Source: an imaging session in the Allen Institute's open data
# At the top of visual cortex, each kind of stimulus has its own cast of cells

For an hour a mouse watched stripes, spots, photographs and a film. Each time the kind of stimulus changed, the active cells at the top of its primary visual cortex were almost completely replaced. Cells that had fired through four minutes of flashing spots fell quiet, and resumed when the spots came back a quarter of an hour later. Photographs and film, both natural scenes, drove largely different neurons. A small group was busiest when the screen was blank, and seven cells fired when the mouse appeared to blink.

## The tissue and the experiment

The primary visual cortex receives the eye's signals through the thalamus, chiefly in its middle layer. Pyramidal cells in layers 2 and 3 combine that input with local inhibition, signals from neighbouring cortex and feedback from higher areas. This session sampled the very top of that sheet, where the nearly cell-free layer 1 gives way to layer 2. Other work found that only about half the neurons in superficial layer 2/3 respond to drifting stripes, against about 90% in layer 4 (O'Herron et al., 2020, eNeuro).

The mouse was a six-month-old female, head-fixed, free to run and given no task. Her excitatory neurons made the calcium indicator GCaMP6s, which brightens when a cell fires. Six planes, 50 to 130 micrometres deep, were imaged six times a second. They yielded 318 cells, found largely by their activity and counted once if seen in several planes. Fewer than 5% lay in the top two planes. Activity is given as a percentage change in fluorescence, after removing the glow of the surrounding axons and dendrites, called the neuropil. A constant background signal probably makes these changes about three times too small.

Five kinds of stimulus came in blocks lasting minutes:

- Drifting stripes (gratings) filling the screen.
- The same gratings in a patch 30 degrees wide.
- Sparse bright and dark spots.
- Photographs, about three a second, as a set of 118 and a loop of 12.
- A 30-second film, shown 30 times.

There were also five minutes of plain grey. The mouse ran for 10% of the time, in 46 sprints typically lasting 8 seconds.

A cell counts here as responsive if it distinguished among the stimuli of one kind better than in shuffled data, with a best response above 10%. By that standard 32% responded to the patch, 30% to the film, 27% to pictures, 14% to full-screen gratings and 11% to spots. Spot responses were confined to small regions of the screen, and 21 of those 35 cells preferred dark to bright.

## 1. The active population changes with the kind of stimulus

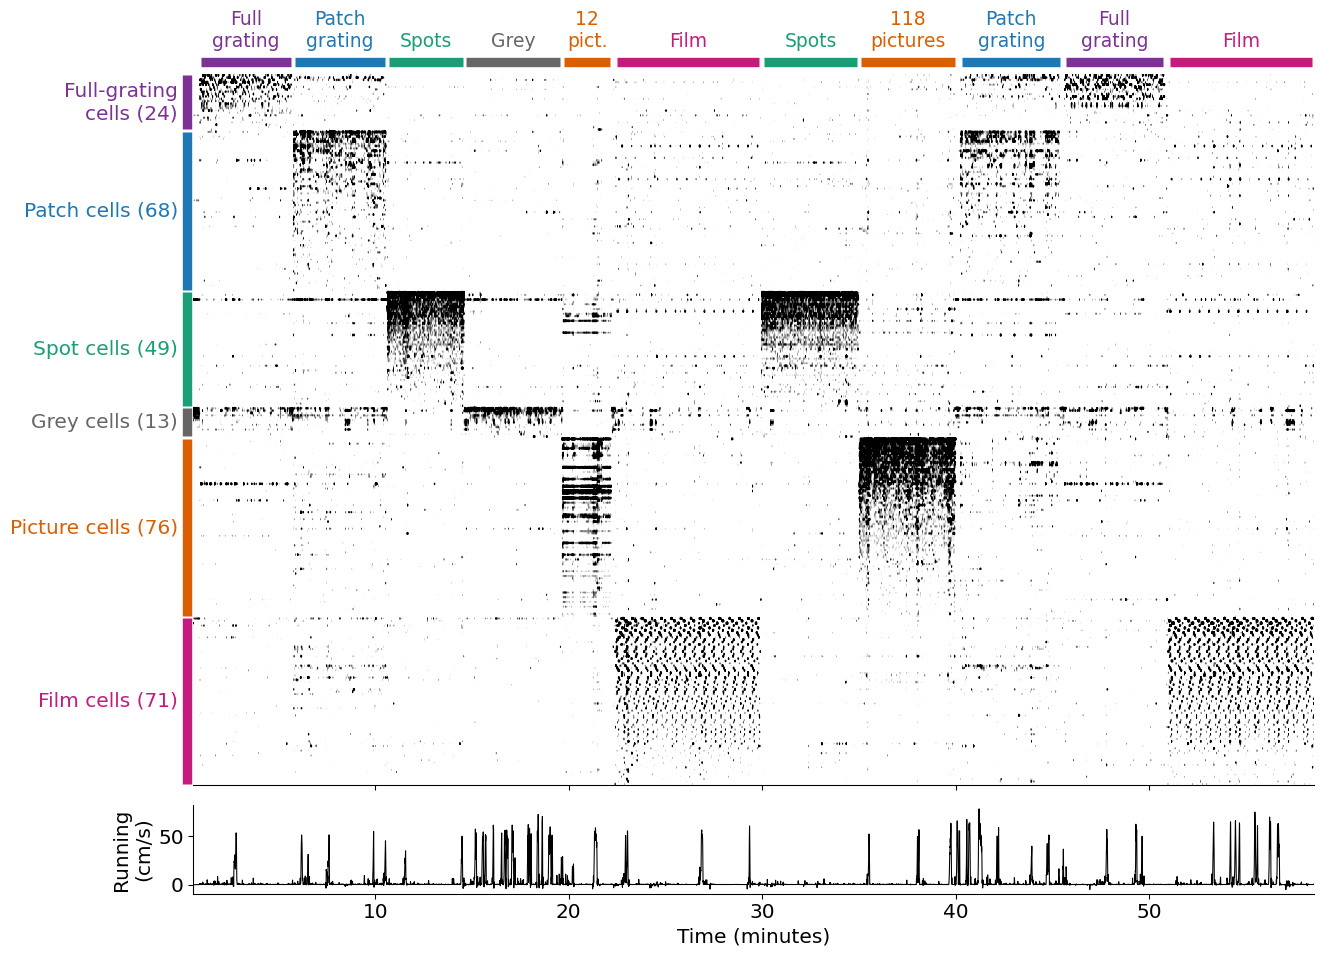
*Each row is a cell, and dark marks are activity. Cells are grouped by what drove them most in the first block of each kind (the first half, for grey and the 118 pictures). The later blocks and halves test that grouping independently.*

Few cells were active at any instant: 2% on grey, 3% during full-screen gratings, 5% during the film, about 7% during patches or spots, and 11% during the 118 pictures. Over the hour, however, 301 cells were clearly active in at least one condition. Of these, 76 favoured pictures, 71 the film, 68 the patch, 49 spots, 24 full-screen gratings and 13 grey.

These loyalties held. In the later block or half, 86% of the cells kept the same favourite, where chance would give 20%. The typical cell produced 80% of its above-noise activity in that one condition, or 64% if small fluctuations are counted too. The pattern of activity across cells correlated at 0.84 to 0.99 when a condition was repeated. Between different kinds it correlated at −0.1 to 0.3. Of 248 responsive cells, 161 responded to just one kind and none to all five. The one-kind share falls to about half if responses half as large are accepted.

Slow drift cannot explain this, because the casts came back after as long as 40 minutes. Loyalty was 84% with running excluded, and stayed at 86% with stronger removal of neuropil. The casts were intermingled: close neighbours shared a favourite 20% of the time, as did distant cells.

A cast need not recognise a category, because different stimuli of one kind also recruited different cells. The patterns for the 12 and the 118 pictures correlated at 0.55, and those for perpendicular gratings at only 0.2 to 0.3. The two halves of the film were as unlike as two different kinds.

Nor need the casts inhibit one another. Only 9 cells responded to both the 118 pictures and the film, against 22 expected from independent preferences. But an unseen pool of silent neurons would create just such a shortfall.

A likely mechanism, untested here, is a high firing threshold, held up by inhibition, so that only a closely matched input produces a burst. Calcium imaging exaggerates the effect by missing isolated spikes. The result fits a survey of many mice in which superficial neurons tended to carry more information about stimulus category than deeper ones (Esfahany et al., 2018, eNeuro).

## 2. Picture cells share a general preference, while film cells each mark a moment

The 96 cells responsive to the film fired in sequence. Of these, 83% had a single main peak in the 30 seconds, and the typical cell stayed above half its peak for 2.8 seconds, including the indicator's slow decay. They were very dependable. A typical cell's smoothed trace correlated at 0.70 between single showings, and its average correlated at 0.98 between blocks almost half an hour apart. A single snapshot of the population identified the correct second of the film 74% of the time, against 3% by chance.

Yet film cells had little in common with each other. How strongly a cell fired in the first half of the film said almost nothing about the second half (correlation across cells −0.02).

Picture cells behaved differently. Each had a few favourite photographs, typically three or four of the 118, and kept them when the order changed. But cells active during one half of the picture set were also the ones active during the other, entirely different half (correlation 0.90). Ranking the cells, which limits the influence of the brightest, narrows the contrast without removing it: 0.61 for pictures and 0.28 for the film. Activity during pictures did not predict activity during either half of the film.

One guess is that picture cells are driven by abrupt replacement of the scene, through inputs that respond briefly and then adapt. Film cells would instead need a particular feature to persist or move through their part of the visual field. A duller possibility remains: dozens of photographs sample more features than 15 seconds of film, and so reveal more of each cell's general excitability.

## 3. A larger grating silences most grating cells and recruits a few others

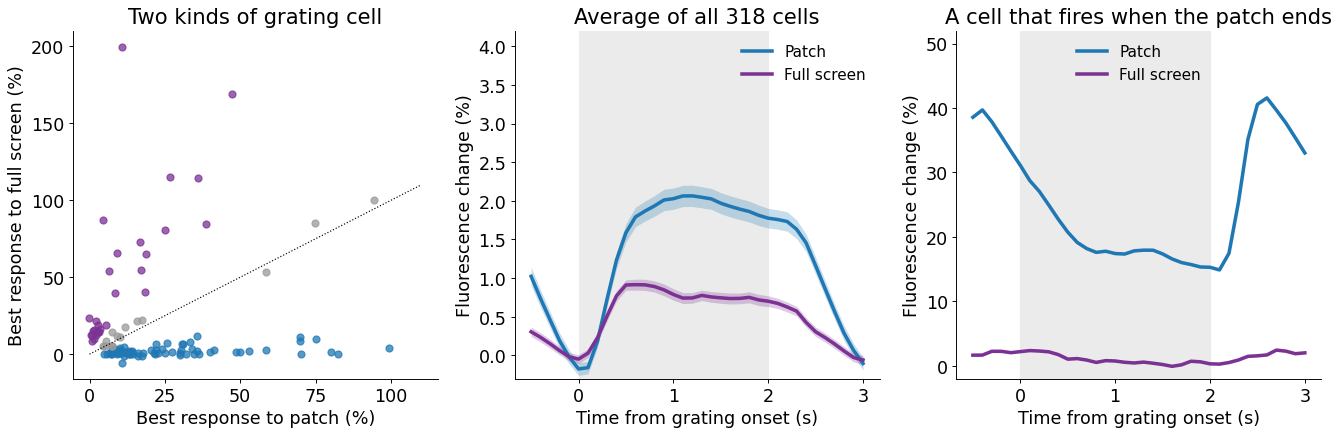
*Left: each grating-responsive cell's best response to the two sizes; blue and purple cells prefer one size at least twofold. Middle: the population average, with the grating shaded. Right: a cell discussed in section 5, which starts high because the previous patch has just ended.*

The full-screen grating contains the patch and much more, yet it evoked only 38% as much activity. The typical patch-responsive cell kept just 10% of its response when its preferred grating filled the screen. The population stayed weaker whichever size came first (34% and 43%), and with the mouse still and pupil size similar (44%). The neuropil fell similarly, to about 40%, so the reduction extends to the surrounding mesh of fibres.

Cells did not all scale down together. Of 119 cells responsive to either size, 74 preferred the patch at least twofold and 29 preferred the full screen at least twofold. Only 16 did neither. The largest grating responses of all were to the full screen, reaching about 200%. Fifteen cells exceeded 50% with the full screen, and 13 did so with the patch. The large grating therefore concentrated activity: ten cells supplied about 40% of the summed increases, against 22% for the patch.

Weakening by a large stimulus is known as surround suppression. In mouse cortex, somatostatin-expressing inhibitory neurons contribute to it (Adesnik et al., 2012, Nature), and they are a likely cause here, though none was recorded. The cells that escape may receive less of that inhibition. Some may simply view a part of the screen that the patch covered poorly. A regional misalignment is unlikely to be the whole explanation, since the neuropil around all 29 preferred the patch.

## 4. Running amplifies whichever cast is active, most of all during pictures

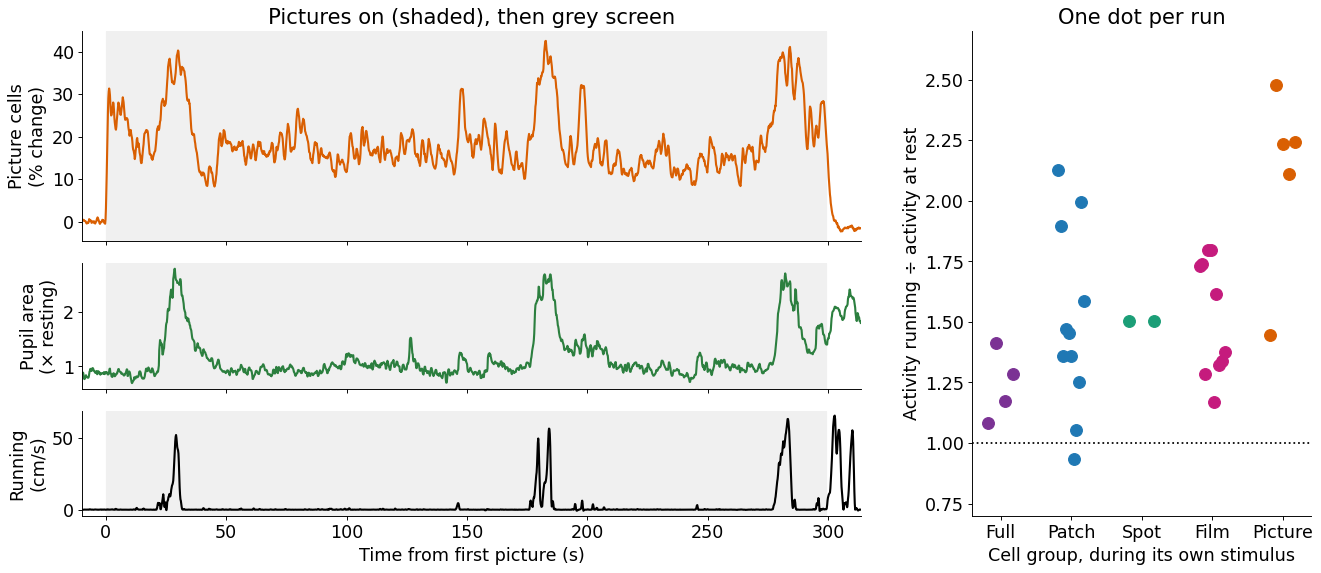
*Left: picture cells rise with each sprint while pictures are showing, but stay silent during the sprints on grey just afterwards. Right: each cast's activity during single runs, relative to the same stimuli at rest.*

During sprints, picture cells were 2.2 times as active as for the same pictures at rest. The increase was nearly universal: 73 of the 74 cells that favoured pictures at rest rose, and 42 more than doubled. The share of all cells active at once went from 9% to 16%.

Other casts gained less. The factor was about 1.5 for film and spot cells, 1.4 for patch cells and a marginal 1.2 for full-screen grating cells. Their members also varied more in direction. Among 72 film cells, 58 rose, while 8 fell by more than 30%. Pupil size during running was similar for pictures and film, and the film runs were slightly faster, so weaker arousal is unlikely to explain the gap. Cells outside the picture cast also rose steeply during pictures, from a very low base. The extra gain may therefore belong to the stimulus more than to the cells. It rests on only five runs, 40 seconds in all.

On grey, running did almost nothing to the population. The active share was 2.4% at rest and 2.3% while running, and picture cells stayed silent. Only seven cells clearly rose, and between three and ten fell, depending on how much neuropil is removed. These runs were as fast but perhaps less arousing: pupil area grew 1.4-fold, against 2.1-fold during pictures or film.

Picture cells outlasted the movement. One to six seconds after a sprint they were still 1.8 times above rest, partly through the indicator's slow decay. Their activity correlated at about 0.8 with pupil size, and equally with whether the mouse had run in the last few seconds. Ten seconds or more from a sprint, their link to the pupil was weak (0.1 to 0.2).

Running thus seems to multiply visual drive while adding little of its own. Other work likewise found excitatory cells largely unresponsive to running in darkness (Pakan et al., 2016, eLife). Neuromodulators that outlast the movement are a plausible cause. A wider pupil also admits more light, and this session cannot separate the two.

## 5. Beginnings excite most of a cast, while endings excite very few cells

A new block usually started with an overshoot. In the first eight seconds of the 118 pictures, picture cells averaged 26%. The same pictures gave 21%, 20% and 16% on later passes, with the mouse still and the pupil small each time. Four in five picture cells showed this decline. Spot cells opened their second block at 24% and settled to 17%, with no change in pupil size. The decline did not continue indefinitely: in the 12-picture loop, activity was 9% both in passes 11 to 20 and in the last six of 40. Adaptation that recovers while a cast is idle would explain this pattern.

Only eight cells clearly brightened when a grating ended, and they did so in at least two ways. Two were silent on steady grey and fired just after the patch vanished. The stronger one, shown at right in the second figure, jumped from 16% to 40% in about half a second, yet ignored the end of full-screen gratings. It signals the disappearance of something local, perhaps by rebounding from inhibition.

Others were resuming activity that the grating had interrupted. Three of these were suppressed by both grating sizes and were active on grey. All three were also among the seven cells that running excited on grey, roughly doubling their activity. More broadly, the 13 cells that favoured grey averaged 13% in the second half of the grey period, against 2% to 5% during stimuli.

Excitation by running combined with suppression by strong gratings is known in inhibitory neurons that express the peptide VIP (Millman et al., 2020, eLife). The cells here carry an excitatory genetic label. A guess is that a few pyramidal cells at the top of layer 2 share inputs with VIP neurons.

## 6. Seven cells report blinks

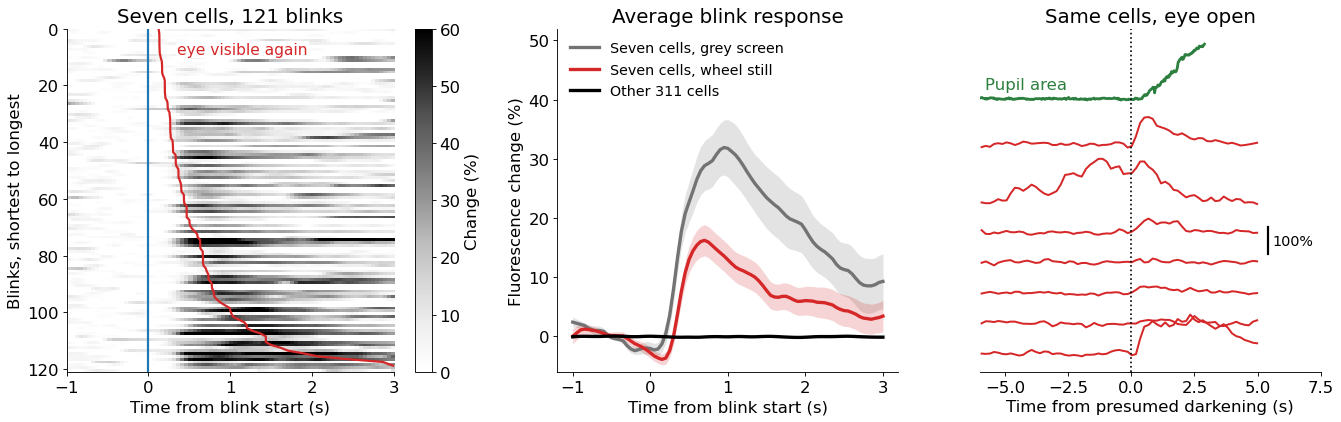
*Left: the seven cells' average response to every blink; the red line marks the blink's end. Middle: the response persists on grey and without running. Right: the same seven cells at the end of the session, when the screen apparently went dark.*

The eye camera lost sight of the eye 121 times, typically for 0.43 seconds. These events are presumed blinks, though 66 came in seven flurries of 13 to 25 seconds that suggest grooming. Seven cells, scattered across the field and three planes, brightened after them by 3% to 46% on average. Each exceeded what time-shifted blinks produced anywhere in the population. The typical other cell changed by less than 0.1%. Five of the seven belonged to the cast that favoured grey, so part of what looked like spontaneous activity followed the animal's own eye closures.

The response was tied to the start of the blink. It reached half its height after 0.38 seconds for blinks lasting about a quarter of a second, and after 0.46 seconds for blinks five times as long. Grating responses took a similar 0.38 seconds. The seven cells averaged 27% for blinks on grey, 13% with the wheel still and 21% for isolated blinks, so they needed no pattern, running or flurry. The 21 briefest events, perhaps tracking glitches, evoked nothing. Brain movement is an unlikely cause, because the signals decayed slowly, like ordinary calcium transients, and the surrounding neuropil changed by only about 2% at most.

Two unlogged events hint at the mechanism. About eight seconds after the last film, the pupil widened more than fivefold in area with the eye open, presumably because the screen went dark. Four of the seven blink cells were among the eight strongest responders in the whole population at that moment. Another was already active, and two responded little. But two of those four were also among the ten strongest responders at the start of the session, when the screen apparently lit up and the eye was briefly untracked.

These cells may therefore detect sudden changes in overall brightness, such as the dimming a closing eyelid supplies. In monkeys, a minority of visual cortical neurons distinguish blinks from external darkening (Gawne and Martin, 2002, Journal of Neurophysiology), so a signal related to the movement itself remains possible.

## 7. Gratings alone miss half the responsive cells

Seventy cells, 22% of the total, met the standard of responsiveness for no stimulus. The share falls to 10% if responses half as large are accepted. Visibility contributes: 31% of the dimmest third of cells were unresponsive, against 15% to 20% of the rest.

Nearly all of them fired, as expected of cells found by their activity. Sixty-three produced at least five large calcium transients, and the typical count was 16 in the hour, against 41 for responsive cells. Several had an identifiable trigger that a test of stimulus preference misses. They included three blink cells, the strongest patch-ending cell, and five cells that were selectively active in both blocks of spots without a strong response to any one spot.

The remainder may be waiting for something that was never shown, though that is a guess. With gratings alone, 63% of the 318 cells would have been called unresponsive, and adding spots, pictures and one short film cut that to 22%.

Truly silent neurons would have gone uncounted. In the three deepest planes, about two-thirds of the dark, cell-sized shapes in the tissue matched no recorded cell, though some will be inhibitory neurons, glia or vessels. Among the cells that could be seen firing in this one mouse, quiet mostly reflected how particular they were about what made them fire.

